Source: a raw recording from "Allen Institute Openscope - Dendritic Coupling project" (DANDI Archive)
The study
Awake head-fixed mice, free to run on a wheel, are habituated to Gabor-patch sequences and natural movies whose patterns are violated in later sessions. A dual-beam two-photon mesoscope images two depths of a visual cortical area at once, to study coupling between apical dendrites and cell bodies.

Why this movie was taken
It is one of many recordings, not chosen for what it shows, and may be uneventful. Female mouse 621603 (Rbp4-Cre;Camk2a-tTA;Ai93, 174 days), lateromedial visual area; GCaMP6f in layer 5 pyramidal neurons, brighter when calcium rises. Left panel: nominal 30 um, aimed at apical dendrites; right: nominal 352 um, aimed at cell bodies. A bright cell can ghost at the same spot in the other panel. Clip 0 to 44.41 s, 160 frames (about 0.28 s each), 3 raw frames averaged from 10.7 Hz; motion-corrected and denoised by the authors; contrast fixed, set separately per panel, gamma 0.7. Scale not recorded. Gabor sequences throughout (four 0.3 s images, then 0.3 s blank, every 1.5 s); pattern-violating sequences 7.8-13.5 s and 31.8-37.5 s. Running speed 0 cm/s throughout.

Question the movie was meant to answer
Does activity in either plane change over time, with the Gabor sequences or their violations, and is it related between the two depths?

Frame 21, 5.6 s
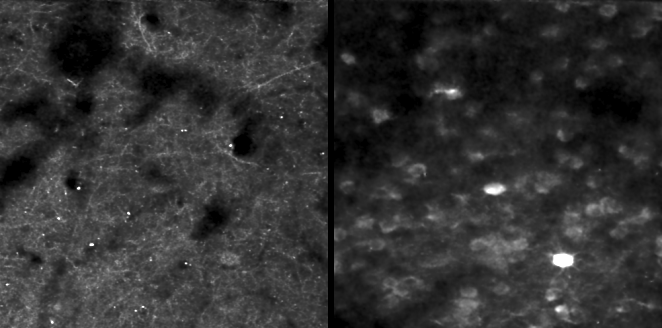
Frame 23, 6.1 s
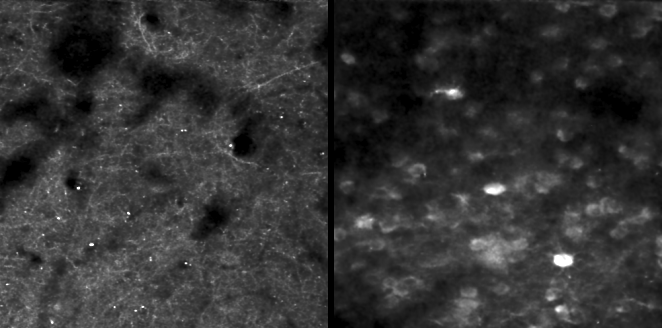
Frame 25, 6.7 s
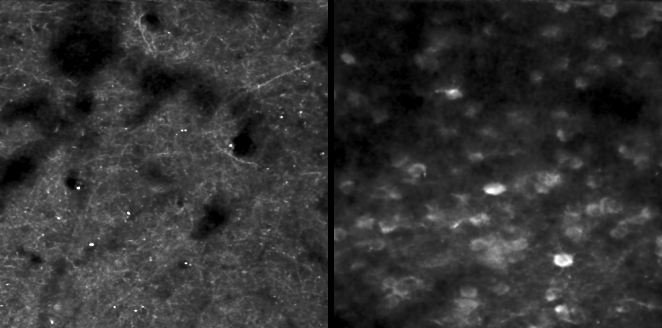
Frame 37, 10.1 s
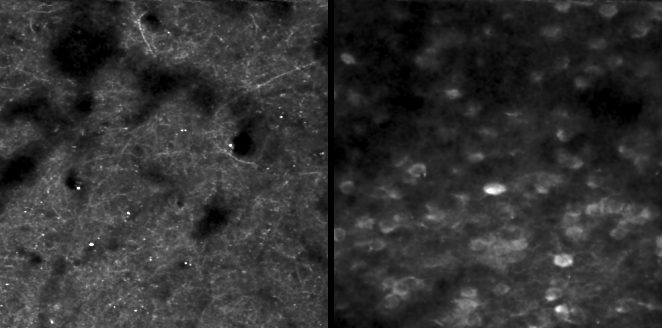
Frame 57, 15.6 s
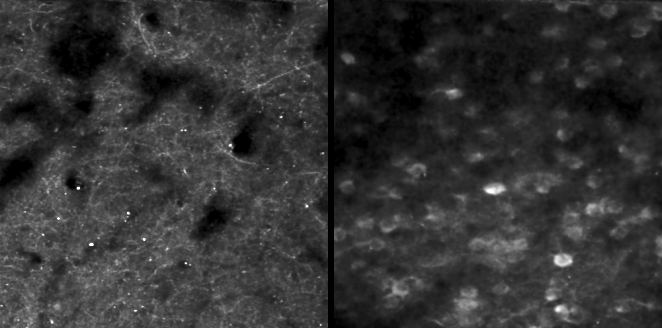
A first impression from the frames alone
Two superficial puncta track one deep neuron through three episodes and may slightly lead it. Seen: both puncta rise and dim with the upper-left soma in its episodes peaking near 5.9, 16.2 and 32.4 s, starting up to about a frame earlier. They are not at its ghost position, and most other bright puncta stay constant. One also rises alone near 1.4 and 44 s. Inference: they could be spines or short tuft stretches of that cell, or boutons sharing or supplying its input. A lead would not fit simple back-propagation, but it is at the limit of 0.28 s frames.

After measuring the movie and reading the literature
Superficial spots follow one deep neuron's activity
In one recording from a mouse visual area, two tiny bright spots near the brain surface brightened with nearly all of the four clear activity bursts of one particular cell about 0.3 mm deeper, perhaps because they are fine branches of that cell, but the hint that the spots go first is too small to trust and the same spots did not do this in a recording from the day before.

The link did not repeat at the same sites. One day earlier the soma was very active, but the expected places of A and B showed 31 and 35 units, no more than background, against 264 and 384 here. Only half the bright puncta found a partner, so a small depth difference or turnover could be responsible. Tracing and unaveraged, undenoised traces, which would decide identity and timing, were not available.

Layer 5 pyramidal neurons send a dendrite to the surface, so part of a deep cell should appear in the superficial plane. In this movie one such match is seen, for one soma with four detected events. Punctum A rises in 4 of 4 soma events and B in 3 of 4; 4 of 4 A events and 3 of 4 B events have a soma event. Their correlations are 0.87 and 0.84, the soma ranks first of 80 deep cells for both, and the match holds in small changes between episodes (0.82 and 0.81, p = 0.016). C is borderline. D and E fail that last test, and their surround also follows the soma.

Some measurements go the other way. B rises at 1.4 s with only a sub-threshold soma change and barely at 16.2 s when the soma rises strongly. A segment near (69,80) tracks this soma but fits another deep cell better. At 32.4 s four other dendrites flash with it, yet they also flash together at frames 102-109 while it is silent. Across four movies 11 of 69 deep cells had some follower. Coincidence alone is therefore weak.

Crosstalk is excluded for A-C by position, right-plane signal and surround subtraction. The frames are three raw frames averaged and denoised, with fixed contrast that clips B in 7 frames and the soma in 9. That could create the apparent lead and part of the gain change, and the 44 s excerpt limits the count; it would not easily create a local match to one of 80 cells.

The lead is not established: A and B precede the soma by 0.2-0.9 frame in three rises, slightly follow it in the fourth, and the cell's own process leads by 0.1-0.2.

My reading is same-cell compartments, tuft, spine or axonal bouton, about 65%; this is inferred. Supporting it, the same soma had other distant followers the day before, the best in 5 of 5 chosen rises, though those too were found by search.

I found no paper on this dandiset. The nearest paper opened, PMC6974354, shows strong soma-tuft coupling in identified V1 layer 5 cells. What remains new is one untraced example in LM.

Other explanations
1. Shared input, or another cell's dendrite or axon, or a bouton supplying this cell (about 27%). For: B active at 1.4 s without a detectable soma event, unequal gain, 11 of 69 deep cells with some follower, coincident dendrites at 32.4 s. One flashing segment near (69,80) tracks the soma outside episodes (0.68) yet matches another deep cell at (141,39) better (0.82 against 0.59), showing that such matches can be misassigned. Against: A and B rank this soma clearly first of 80.
2. Dendrite-first initiation (about 4%, inside the same-cell reading). For: A and B lead in three of four rises, more than the process does, and unrelated dendrites lag by 0.3 frame at 32.4 s. Against: not at 16.2 s; mostly under one frame; denoising can spread a noisy onset backward (inference); small compartments rise faster.
3. Crosstalk (under 2% for A-C). It explains (116,92) and may explain part of D and E.
4. Denoising, movement or chance choice of puncta (about 6%). Against: local signal, shift nulls; denoising acts per plane file (inference from the separate files).

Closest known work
Nearest: PMC6974354 (passages opened): V1 layer 5 soma, trunk and tuft semi-simultaneously; almost all tuft events seen in the soma, about 40% of somatic events attenuate toward the tuft, under 3% branch-specific; some spine signals independent of the dendrite. Same: superficial signals follow the soma. Differs: connected, identified cells in V1. Left as new: only an untraced example in LM.
PMC6821494 (passages opened): soma or trunk with contiguous dendrite and spines, motor cortex; most dendritic transients coincide with global events, independent ones more common in L5 tufts. Differs: connected dendrites, other area.
PMC10860604 (passages opened) and PMC10192216 (passages opened): same programme, separate recordings; the latter says ROIs correlated above 0.8 could be merged.
PMC6727359 (passages opened): L5 slender- and thick-tufted visual neurons have dendrite in L1; passages did not settle axons in L1.
PMC13537764, PMC13174336 (search results only, not opened): tuft versus soma encoding in frontal L5 cells.

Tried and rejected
Crosstalk for A-C. Chance choice of puncta and choice of soma (80 cells). My own first correction, that B never rises alone: the soma's +16 at 1.4 s is below detection, so it is only partly a correction. D and E as firm members (outside-episode p 0.11 and 0.27). The segment near (69,80) as this cell's branch: matches another cell better. The four dendrites at 32.4 s as its tuft. Excess of left-plane flashes in soma windows: 27 of 104, shift p = 0.08. Clipping as cause of the lead: unclipped soma rim gives the same timing. First cross-day registration failed on a library error, then done.

